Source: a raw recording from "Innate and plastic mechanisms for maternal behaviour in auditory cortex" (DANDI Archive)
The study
Isolated mouse pups emit ultrasonic distress calls, and virgin females can learn to retrieve them while co-housed with a mother and litter. The authors imaged calcium in excitatory or inhibitory neurons of female auditory cortex during pure tones, recorded pup calls and calls morphed in tempo, to ask how much sensitivity to calls is innate and how experience and oxytocin shape it.

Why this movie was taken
It samples inhibitory neurons in an experienced (co-housed) virgin, mouse EV105 (C57BL/6), left auditory cortex, in vivo, while calls with changed inter-syllable intervals were played. The session name includes 71b, listed as a prototypical call; its numbers are not explained. One grey two-photon panel; a cell brightens as calcium rises with firing. The indicator is not named. Clip 0 to 59.14 s, 232 frames at about 3.9 per second, from raw frames 729-962 of 2020. A 3-frame running mean (0.8 s) blurs fast changes; light smoothing, fixed contrast, gamma 0.7. No motion or bleaching correction. Scale and sound times are not recorded, so changes cannot be tied to a call; orientation may be rotated or mirrored.

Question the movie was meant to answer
Do inhibitory neurons change in brightness while morphed calls are played, which ones, and when?

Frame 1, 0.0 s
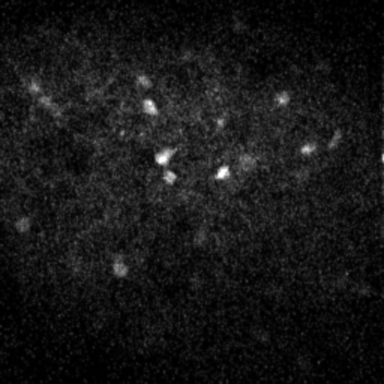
Inhibitory interneurons in this female's auditory cortex make up a minority of cortical cells, and the indicator picks out about a dozen somata scattered through otherwise dim tissue. In cortex generally, such GABA-releasing cells are driven by thalamic input and by neighbouring excitatory neurons; they then restrain those neurons and sharpen when and to what they fire. Spikes open voltage-gated calcium channels, so a burst should brighten a soma quickly, with a slower fade as calcium is pumped out and the indicator lets go of it. The experiment asks whether calls with altered syllable spacing recruit these cells in a virgin that has lived with pups, where inhibition could help set how far tempo may stray before a call stops being treated as one.

At the start the cells differ widely. A central neuron with a tapering process, probably a proximal dendrite, is among the brightest; its close neighbour is weaker, another compact cell nearby is equally strong, and a rounder cell beside that one is barely above the neuropil. The bright cells may be firing, but higher indicator expression, better focus or resting calcium would look the same in one frame. This is therefore a baseline; only change within each cell can report activity.

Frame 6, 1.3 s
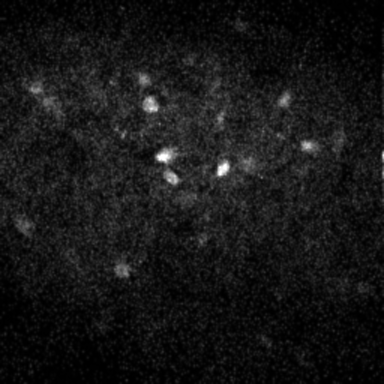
No interneuron shows a convincing calcium rise in this interval; instead the tissue itself seems to have shifted slightly in depth. From about 0.8 s, cells far apart change outline together. The central neuron loses its tapering process, its close neighbour lengthens, and the bright soma nearer the dorsal or ventral edge (orientation is unknown) becomes rounder with a dimmer middle. A slender process at one flank fades while a faint soma emerges below the central pair. Spiking changes how bright a cell is, not which slice of it is sampled, so brain movement from breathing, posture or a small body movement is the likelier cause.

The rounder soma's dim centre would fit an indicator kept out of the nucleus, as many calcium sensors are. The strongest cells stay strong throughout, which fits high expression or steady firing and cannot separate them. Small brightness differences across this shift should not be read as responses.

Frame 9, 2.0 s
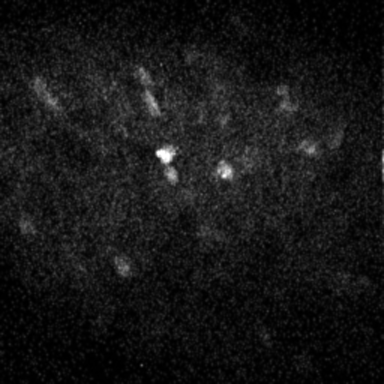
No interneuron shows a separable calcium response here; the cortex is still moving. The rounder soma is drawn out gradually into a narrow oblique streak, the cell just above it lengthens along nearly the same slant, and the pair of weak somata at the flank merges into a similar streak. Interneuron somata do not remodel within 0.7 s, and firing would not stretch several cells along one axis. Breathing or heartbeat pulsation probably displaces the brain while each slow frame is scanned, so I would revise the earlier pure depth shift to include sideways motion; the "dendrite" on the central neuron may also have been such a distortion.

The compact bright neuron beside the central pair broadens as its peak weakens, and two cells on its far side spread and dim, as smearing or lost focus would produce. The central neuron stays strong and becomes more compact, but its small brightness changes cannot be credited to spiking.

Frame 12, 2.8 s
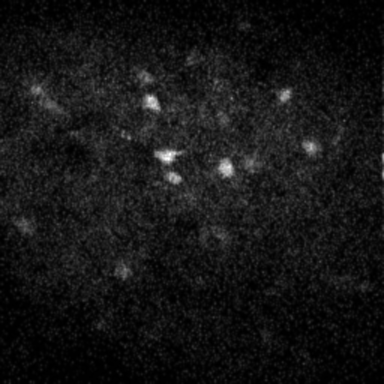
The interneurons regain compact outlines, but the cortex has not come back: it now sits farther from its starting place, by about a third of a soma width, and no calcium rise can be separated from that movement. The soma that had been drawn into an oblique streak shortens step by step into a compact, brighter body, while a split, faint cell across the field gathers into one small soma over the same 0.8 s. Because brightening goes with recovery of shape in cells far apart, it probably reflects better sampling of each soma, as the tissue moves less during each scan, rather than a shared burst of firing.

The central neuron regains a thin lateral taper as its peak softens. Since the taper returns while neighbours become less distorted, my suggestion that it was only distortion looks weaker; a proximal dendrite coming back into the plane is again plausible. The softer peak could include calcium clearance, but the changing outline prevents that reading. The weak pair at the flank remains partly streaked.

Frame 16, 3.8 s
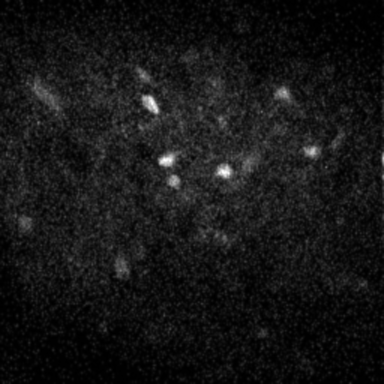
No interneuron shows a clear calcium response; the cortex is still being displaced, reaching about 0.4 of a soma width near 3.3 s before it starts back. The flank pair merges again into an oblique streak and the bright soma nearer the edge lengthens along the same slant, much as they did at 2.0 s. The central pair, the compact bright neuron and the cell beyond it shift together by a fraction of a soma, while the two faint somata farther along that direction shift slightly back toward them. Living tissue is unlikely to compress that way within a second; pulsation caught at different phases during each slow scan explains it better.

The compact neuron peaks more brightly as it narrows, then widens again, while the central pair's weaker cell stretches, dims and becomes round again. Calcium could contribute, but these shape changes fit altered sampling better. The recurrence suggests breathing or heartbeat rather than a single body movement, though the slow frame rate hides the true rhythm.

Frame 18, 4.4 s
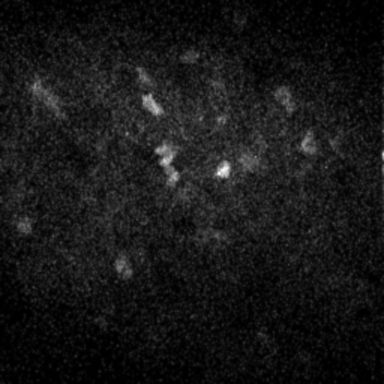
The somata give no readable calcium signal because renewed displacement breaks up their outlines, but the neuropil between them brightens. Its glow rises by about a tenth from 3.3 to 4.1 s, across well separated patches, and stays up at 4.4 s. Neuropil pools many axons and dendrites, so modest shared activity is possible, though the cortex is moving too much to be sure.

The central neuron divides into two lobes by 4.1 s and its weaker neighbour stretches up to meet it, so the pair looks like a jagged chain. The two cells beyond the compact bright neuron spread and dim together, one turning into a hollow crescent. Calcium clearance could dim them, but it would not reshape them at the same moment; movement during scanning, with successive positions averaged together, is more likely, and the apparent contact is no evidence that the two cells joined.

The compact neuron narrows and tilts but stays strong, which fits high expression or sustained firing. Because hollow outlines now appear alongside split ones, I trust the dim soma centre noted at 1.3 s less as a sign of indicator kept out of the nucleus.

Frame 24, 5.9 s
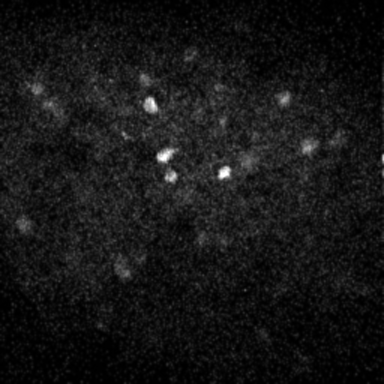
The cortex comes back toward rest, and the interneurons regain separate outlines without a calcium rise I can credit to firing. Recovery is staggered and still incomplete at 5.9 s, when the field lies about a sixth of a soma width from its start. The central pair is still joined at 5.1 s and parts at 5.4 s, while the soma across the field toward the dim region and the one at the near flank stretch obliquely from 4.6 to 5.1 s before shortening. The streaked flank pair resolves last, into two weak somata. Such timing fits a movement caught at different scan phases. The neuropil glow that rose near 4 s fades slowly over the same second and a half.

The central and compact neurons become clearly brighter, but as they narrow; concentrating the same signal into a smaller outline would do this without added calcium. The rounder, faint cell beside the compact neuron hardly changes, which argues against a burst in every cell. The central neuron's taper returns on the same side as at 0.0 and 2.8 s, strengthening the proximal dendrite reading. Outlines stay fairly stable from 5.4 s, so this is a better baseline than the earlier distorted frames.

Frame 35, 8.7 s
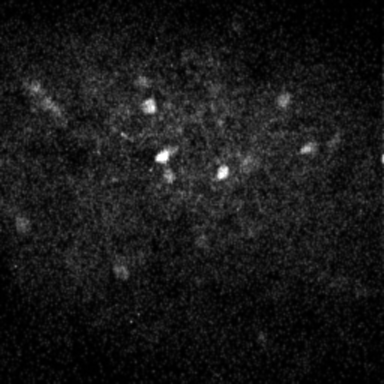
The neuropil around the interneurons lights up abruptly, the first good sign of shared activity in this cortex. From 7.9 to 8.7 s its glow rises by about a fifth across almost the whole labelled field while the unlabelled margin barely changes, and the rise may be sharper than the averaging lets us see. In other cortex, neuropil calcium reports the summed activity of many axons and dendrites and can be more reliable than single somata (PMC5519560). Here it would be mostly neurites of labelled interneurons, with some out-of-focus cells, calcium entering many of them at once.

The somata do not jump with it. From 5.9 to 7.2 s they hold their outlines. At 7.7 s the compact neuron broadens and softens, the soma nearer the edge lengthens and the central neuron dims, and all three largely recover by 8.2 s, as a brief displacement would produce. A depth shift cannot easily explain so broad a neuropil rise. The central neuron's weaker neighbour fades gradually, through falling calcium or slow drift.

The central neuron's taper persists, further supporting a proximal dendrite. A finer process shows briefly beside the compact neuron around 6.9 to 7.2 s, probably a neurite crossing the plane.

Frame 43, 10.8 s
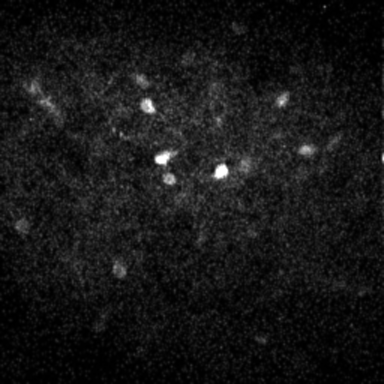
The neuropil glow passes its peak near 8.7 s and then declines slowly, as calcium is cleared after shared activity, while the compact neuron beside the central pair gives the first plausible somatic rise. It gains about a fifth between 9.0 and 9.7 s and more by 10.8 s, while its outline widens slightly. Earlier gains came with narrowing, so concentration of the same signal explains this one less well. Its centre is at the top of the display, so its true rise could be larger. Firing is possible about a second after the neuropil began to brighten, but a small depth change could still bring more of its soma into the plane.

The central neuron softens by 9.5 s and then recovers, and the faint cell beside the compact neuron fades around 10.0 to 10.5 s, so the somata are not acting together. From 10.5 s the central neuron's weaker neighbour becomes rounder and begins to brighten.

The soma nearer the edge shows a dim centre at 10.5 and 10.8 s in calmer tissue, reviving the idea of an indicator kept out of the nucleus. The flank streak persists while other somata stay compact, so it is probably partly a real process, not only smearing as I suggested.

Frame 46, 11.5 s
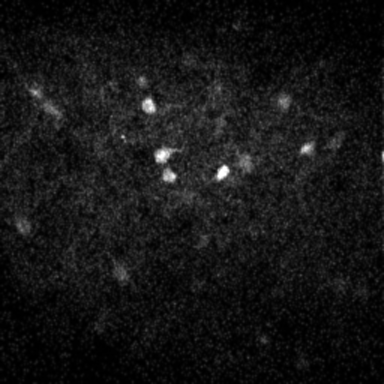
The central neuron's weaker neighbour gives the strongest somatic calcium candidate so far. Its signal climbs by about a third between 10.8 and 11.5 s, to nearly twice its level at 10.2 s, while the soma hardly changes width. Spreading or narrowing of the same light would not do this, whereas firing would, and it follows the neuropil brightening by two to three seconds. The outline shifts from round to pear-shaped, so a small depth change may contribute.

Elsewhere the plane has moved slightly. The compact neuron loses area from 11.0 s and is narrow but still bright at 11.5 s, while the faint cell beside it becomes broader and clearer; clearance could shrink the compact cell's signal, but a tilt of the plane explains both. The central neuron's soma widens and its peak dims while its process becomes thinner, longer and better defined, which falling calcium alone would not do; that process is now quite convincing as a proximal dendrite.

Farther away, one soma blurs and the soma nearer the edge elongates and loses its dim centre. The neuropil glow keeps falling, so the weaker neighbour is not simply following it.

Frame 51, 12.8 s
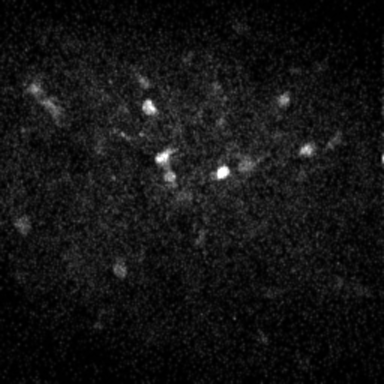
The central neuron's weaker neighbour completes a rise and fall: it peaks near 11.8 s and loses about a quarter of its signal by 12.8 s, while it rounds up again. A burst followed by clearance fits that course, but some of the fall comes with a changed outline, so movement may share in it. The neuropil continues its slow decline through the same second, about four seconds past its peak.

The central neuron narrows and brightens at 12.0 to 12.3 s as its dendrite thickens, then dims by 12.8 s while a broad, faint bridge appears toward its weaker neighbour. A brief burst could brighten it, but the changing outline and the bridge, like the one at 4.4 s, favour displacement.

The compact neuron regains its width by 11.8 s and stays strong. The faint cell beside it dims, then returns by 12.8 s without the compact cell losing signal, so the trade-off between them is not fixed. Beyond the central neuron, the isolated bright dot resolves from 12.3 s into a short beaded line, probably a neurite entering the plane. Interneuron dendrites are often beaded, but its parent soma is not visible.

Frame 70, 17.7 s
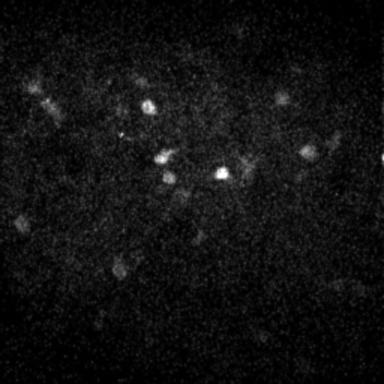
Calcium in the neuropil finishes its long fall, reaching its lowest level at 17.7 s, about a third below the peak at 8.7 s. The decline slows as it goes and outlines stay fairly steady, so clearance after shared activity is likely, with some loss by bleaching possible. The central neuron's weaker neighbour brightens once more at 13.6 s and then fades over some two seconds while it stays round, a time course that suits a second burst and clearance.

The compact neuron stays bright, which suits high expression or steady firing. The central neuron softens at 15.4 s, sharpens by 16.1 s and dims again at 17.7 s, while its dendrite stays on the same side. The broad bridge to its weaker neighbour thins after 12.8 s to a fine line still visible at 14.6 and 15.6 s. A neurite crossing between the cells is therefore plausible alongside the smearing.

The soma nearer the edge keeps a dim centre in several calm frames from 14.3 s, which strengthens the reading that its indicator is kept out of the nucleus. At 17.7 s one cell beyond the compact neuron dims, another broadens, and the faint cell becomes ragged as the field shifts slightly, so the plane has probably moved again.

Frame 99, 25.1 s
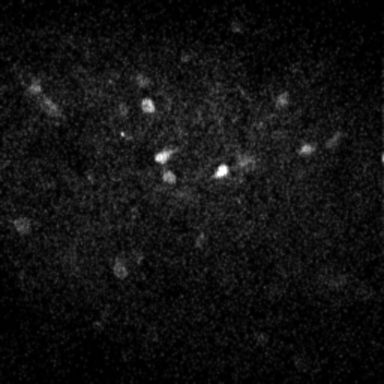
The neuropil brightens twice more, weakly, while the somata mainly follow movement. Its glow rises by about a tenth from 17.7 to 18.7 s and by about 6% near 22.5 s, each time falling back within two seconds. The first begins about 10 s after the large rise at 8 s. Both are modest, but they have the quick rise and slower fall expected of shared calcium entry.

The central neuron swings up at 18.9 s, down at 19.5 s, up again from 20.0 to 21.0 s and at 22.5 s, and down at 23.8 s. A modest bout of firing is possible, but the compact neuron also softens at 23.8 s as the field shifts slightly and the faint cell beside it becomes rounder and clearer, so a small depth change explains all three. At 18.9 s the two cells beyond the compact neuron are compact again, which supports the plane shift suggested at 17.7 s over reduced firing.

The compact neuron repeatedly shows a short taper toward the central pair, probably the base of a neurite. The soma nearer the edge again has a dim centre, and a weaker soma far across the field now looks ring-like too, modestly supporting exclusion of the indicator from the nucleus.

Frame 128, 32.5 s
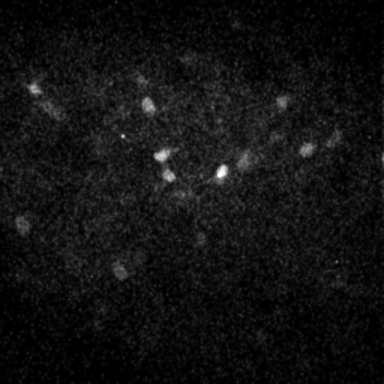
The neuropil brightens again across the field, by about a fifth from 28.2 to 29.7 s, after several somata had dimmed together. It is the third such rise to begin about 10 s after the last, following those near 8 and 18 s. A regular external drive such as playback could space them so, but that is a guess, since sound times are missing.

The compact neuron and both cells of the central pair are low at 27.4 to 28.4 s and climb with the neuropil. The compact neuron dips once more at 30.0 s, becomes broad, round and strong at 31.2 s, and is narrower and weaker by 32.5 s. The weaker neighbour peaks at 32.0 to 32.3 s, about three seconds after the neuropil, with a lag like that at 11.8 s. Short bursts could do this, but the faint cell beside the compact neuron is clearest when the compact neuron is weak, at 27.6 and 30.0 s, and fainter at its peak, as a tilting plane would produce.

By 32.5 s the central neuron has softened, the soma nearer the edge dims and lengthens, and one end of the flank streak becomes compact as the rest fades. Shared calcium is thus likelier in the neuropil than in the somata.

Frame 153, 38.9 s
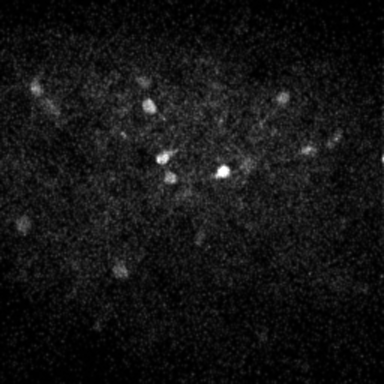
The neuropil starts another field-wide rise at 38.7 to 38.9 s, again about 10 s after the last, following small fluctuations near 34.6 and 35.8 s. It has only begun by the end of this interval, so how far it will go is not yet known.

The compact neuron holds a high signal with interruptions, which does not make sustained firing clearly more likely. It is bright at 33.5 s, softens at 34.8 to 35.3 s, and is strong at 36 to 37.9 s; at 38.1 to 38.7 s it loses about a fifth of its signal and turns ragged and broad, then is compact and bright at 38.9 s. Its level is no higher than at 12 to 16 s, so high expression sampled through a moving plane explains it well. Its taper toward the central pair is visible through much of this time.

The central neuron dips at 35.3 s, brightens to 36.9 s, softens from 37.4 to 38.4 s and partly recovers, while its weaker neighbour fades gradually. At 38.9 s thin processes extend from the soma nearer the edge and from one far across the field. These are probably neurites entering the plane, rather than new growth, which supports a late depth shift.

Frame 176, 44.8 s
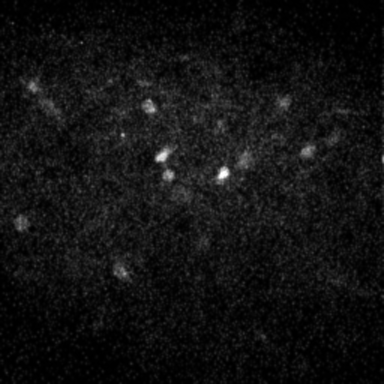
Neuropil and somata brighten together here, the nearest thing yet to a shared interneuron response. The neuropil glow climbs in steps to a peak at 40.7 s, about a fifth above its level at 37 s, and falls back by 44.8 s. The central neuron's weaker neighbour gains about half at 40.4 to 41.2 s while becoming no wider, dips at 42.0 s and is high again to 43.5 s. The compact neuron, the central neuron and one cell beyond them rise more modestly around 41 s. Shared calcium entry fits the neuropil and the weaker neighbour best; small movements probably shape the rest.

The faint cell beside the compact neuron is clear at 39.9 and 42.0 s, when the compact neuron is slightly lowered. Because it also runs opposite to the central neuron and other somata, a tilting plane is a better reason than inhibition between two cells.

At 44.8 s the compact neuron, the weaker neighbour and the soma nearer the edge drop as the field shifts slightly, so that drop looks more like movement than clearance. The fine processes of 38.9 s are lost by 39.9 s. A thin line joins the central neuron to its weaker neighbour at 40.7, 43.5 and 44.5 s, strengthening the neurite reading.

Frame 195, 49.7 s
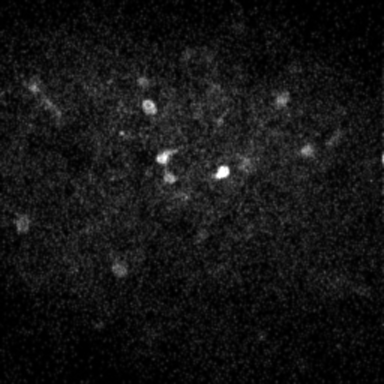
The neuropil brightens twice in this interval, by about a tenth each time: from 45.1 to 45.8 s, and again from 48.9 to the end, about 10 s after the rise at 39 s. The first does not fit that spacing, so not every rise keeps the same rhythm.

The compact neuron keeps a high resting signal, and its brief dips look like movement rather than calcium clearance. It regains its strength by 45.6 s, weakens after 47.4 s, turns ragged and dim with its taper exposed at 48.9 s, then is round and strong at 49.7 s. A pause and renewed burst could do this, but the whole field is displaced at 48.9 s, the central neuron also dims and recovers, and a soma toward the dim region lengthens and rounds up again. The faint cell beside the compact neuron is clearer during the dip and weaker afterwards, as a tilting plane would produce. Some of the somatic recovery at 49.7 s could still be calcium, because the neuropil is rising then too.

At 49.7 s the soma nearer the edge forms its sharpest ring so far, and the central neuron's weaker neighbour looked ring-like at 46.3 s. Both strengthen the case for indicator kept out of the nucleus.

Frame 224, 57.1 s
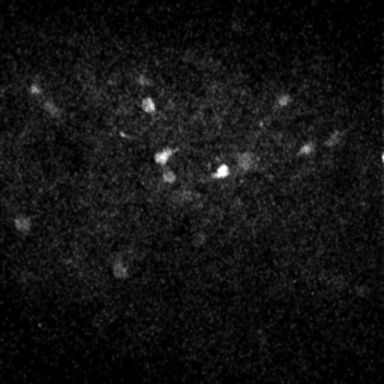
The neuropil tops out at 50.2 s, about a tenth above its level at 48 s, and then drifts down with only small ripples. Several somata are bright with it, so modest shared calcium entry is possible, though they are also recovering from the displacement at 48.9 s.

The compact neuron shows no rise and decay of its own, so steady firing and high expression still cannot be separated. It narrows around 50.9 and 52.2 s, rounds up by 53.3 s and then stays strong. The faint cell beside it is clear at 51.2 and 52.2 s, when the compact neuron is narrow, but also at 55.8 and 57.1 s while it is bright. The opposition is therefore loose, as expected if a moving plane samples both, and gives no support to inhibition between them.

The central neuron dims at 55.8 s as its dendrite appears curved and its weaker neighbour lengthens; the field shifts at that moment, and the central neuron largely recovers by 57.1 s. The fine line between the two shows again at 54.5 and 57.1 s, after earlier views at 15.6 and 43.5 s, so a neurite is more plausible than smearing.

The soma nearer the edge loses its ring by about 53 s, probably because the plane now cuts cytoplasm beside the nucleus.

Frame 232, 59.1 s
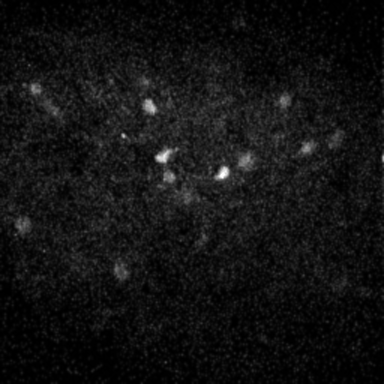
The interneurons finish the clip near their resting calcium levels, with no burst in any one cell. The neuropil sinks to a low at 58.4 s and turns up slightly by 59.1 s, too late to follow. The compact neuron stays strong through 58.9 s, then narrows and loses some signal at 59.1 s as its taper shortens and the faint cell beside it becomes clearer. Calcium clearance could begin this way, but the two neighbours changing together fits a small depth shift, and no later frame can decide.

The faint bridge from the central neuron to its weaker neighbour persists from 57.1 to about 58.9 s, longer than the averaging window, while both somata hold their shape. That strengthens the fine neurite reading, although overlap in the plane does not show a synapse.

Over the minute, the repeated neuropil rises, most clearly at 8, 29 and 39 s, are the best evidence of activity, with the weaker neighbour's bursts near 12 and 41 s next. The compact neuron's high signal could be expression alone. Without sound times, this stretch neither assigns a response to the morphed calls nor shows that these interneurons ignore them.

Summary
Inhibitory interneurons in auditory cortex are known to be driven by thalamic and local excitatory input and to restrain their neighbours, shaping when those fire to sound. Spikes admit calcium, so a burst should brighten a soma or neurite quickly, followed by slower decay, without changing its outline.

About a dozen interneurons were visible. From about 0.8 to 5.1 s, somata far apart stretched, split and recovered as the field moved by up to 0.4 of a soma width, which fits brain movement rather than firing. Smaller shifts continued throughout, as at 17.7, 48.9 and 55.8 s, and most somatic flicker followed them.

The neuropil, by contrast, brightened across the labelled field by about a fifth within a second from 7.9 s (8.7 s shown), then declined until 17.7 s. It rose again by about a tenth near 18 and 49 s and about a fifth near 29 and 39 s, with others near 4, 22 and 46 s. The central neuron's weaker neighbour nearly doubled its signal by 11.8 s, brightened again at 13.6 and 32.3 s, and gained about half near 40.7 s. The compact neuron was bright from 0.0 s to the end.

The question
The movie gives a partial answer. Inhibitory neurons probably did change in brightness, most reliably as a shared neuropil signal, which in other cortex pools many axons and dendrites (PMC5519560). Among somata, the weaker neighbour is the best candidate, because it brightened without widening at 11.5 and 41 s; several others rose modestly near 41 s, but movement could account for that. The compact neuron's high level fits expression at least as well as steady firing, and its near-maximal display hides rises. Because sound times are missing, no change can be assigned to a morphed call. Brief or weak responses could have been blurred by the running mean.

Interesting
1. Neuropil rises began near 8, 18, 29, 39 and 49 s, about 10 s apart. Another recording from this animal, with prototypical calls, shows five at similar spacing. Playback at a fixed interval is a natural guess; spontaneous population activity or arousal is the alternative, since other rises fell between. Confidence is high that the neuropil signal rose, moderate to low about what paced it. Sound times, or the same field in silence, would test it.

2. The weaker neighbour peaked about two to three and a half seconds after the neuropil began to rise, at 11.8, 32.3 and 40.7 s, but hardly responded after the rises near 18 and 49 s. It may be recruited late, for example by slow modulation or release from inhibition. Confidence is low to moderate, as a depth shift could contribute. Motion-corrected traces against a calcium-independent marker would test it.

3. A faint line joined the central neuron to this neighbour in many calm frames (15.6, 43.5, 54.5, 57.1 to 58.9 s). It could be a neurite of either cell, or a passing one, and might allow inhibition or electrical coupling. Confidence is moderate for a neurite, low for contact. A high-resolution depth stack and paired recordings would test it.

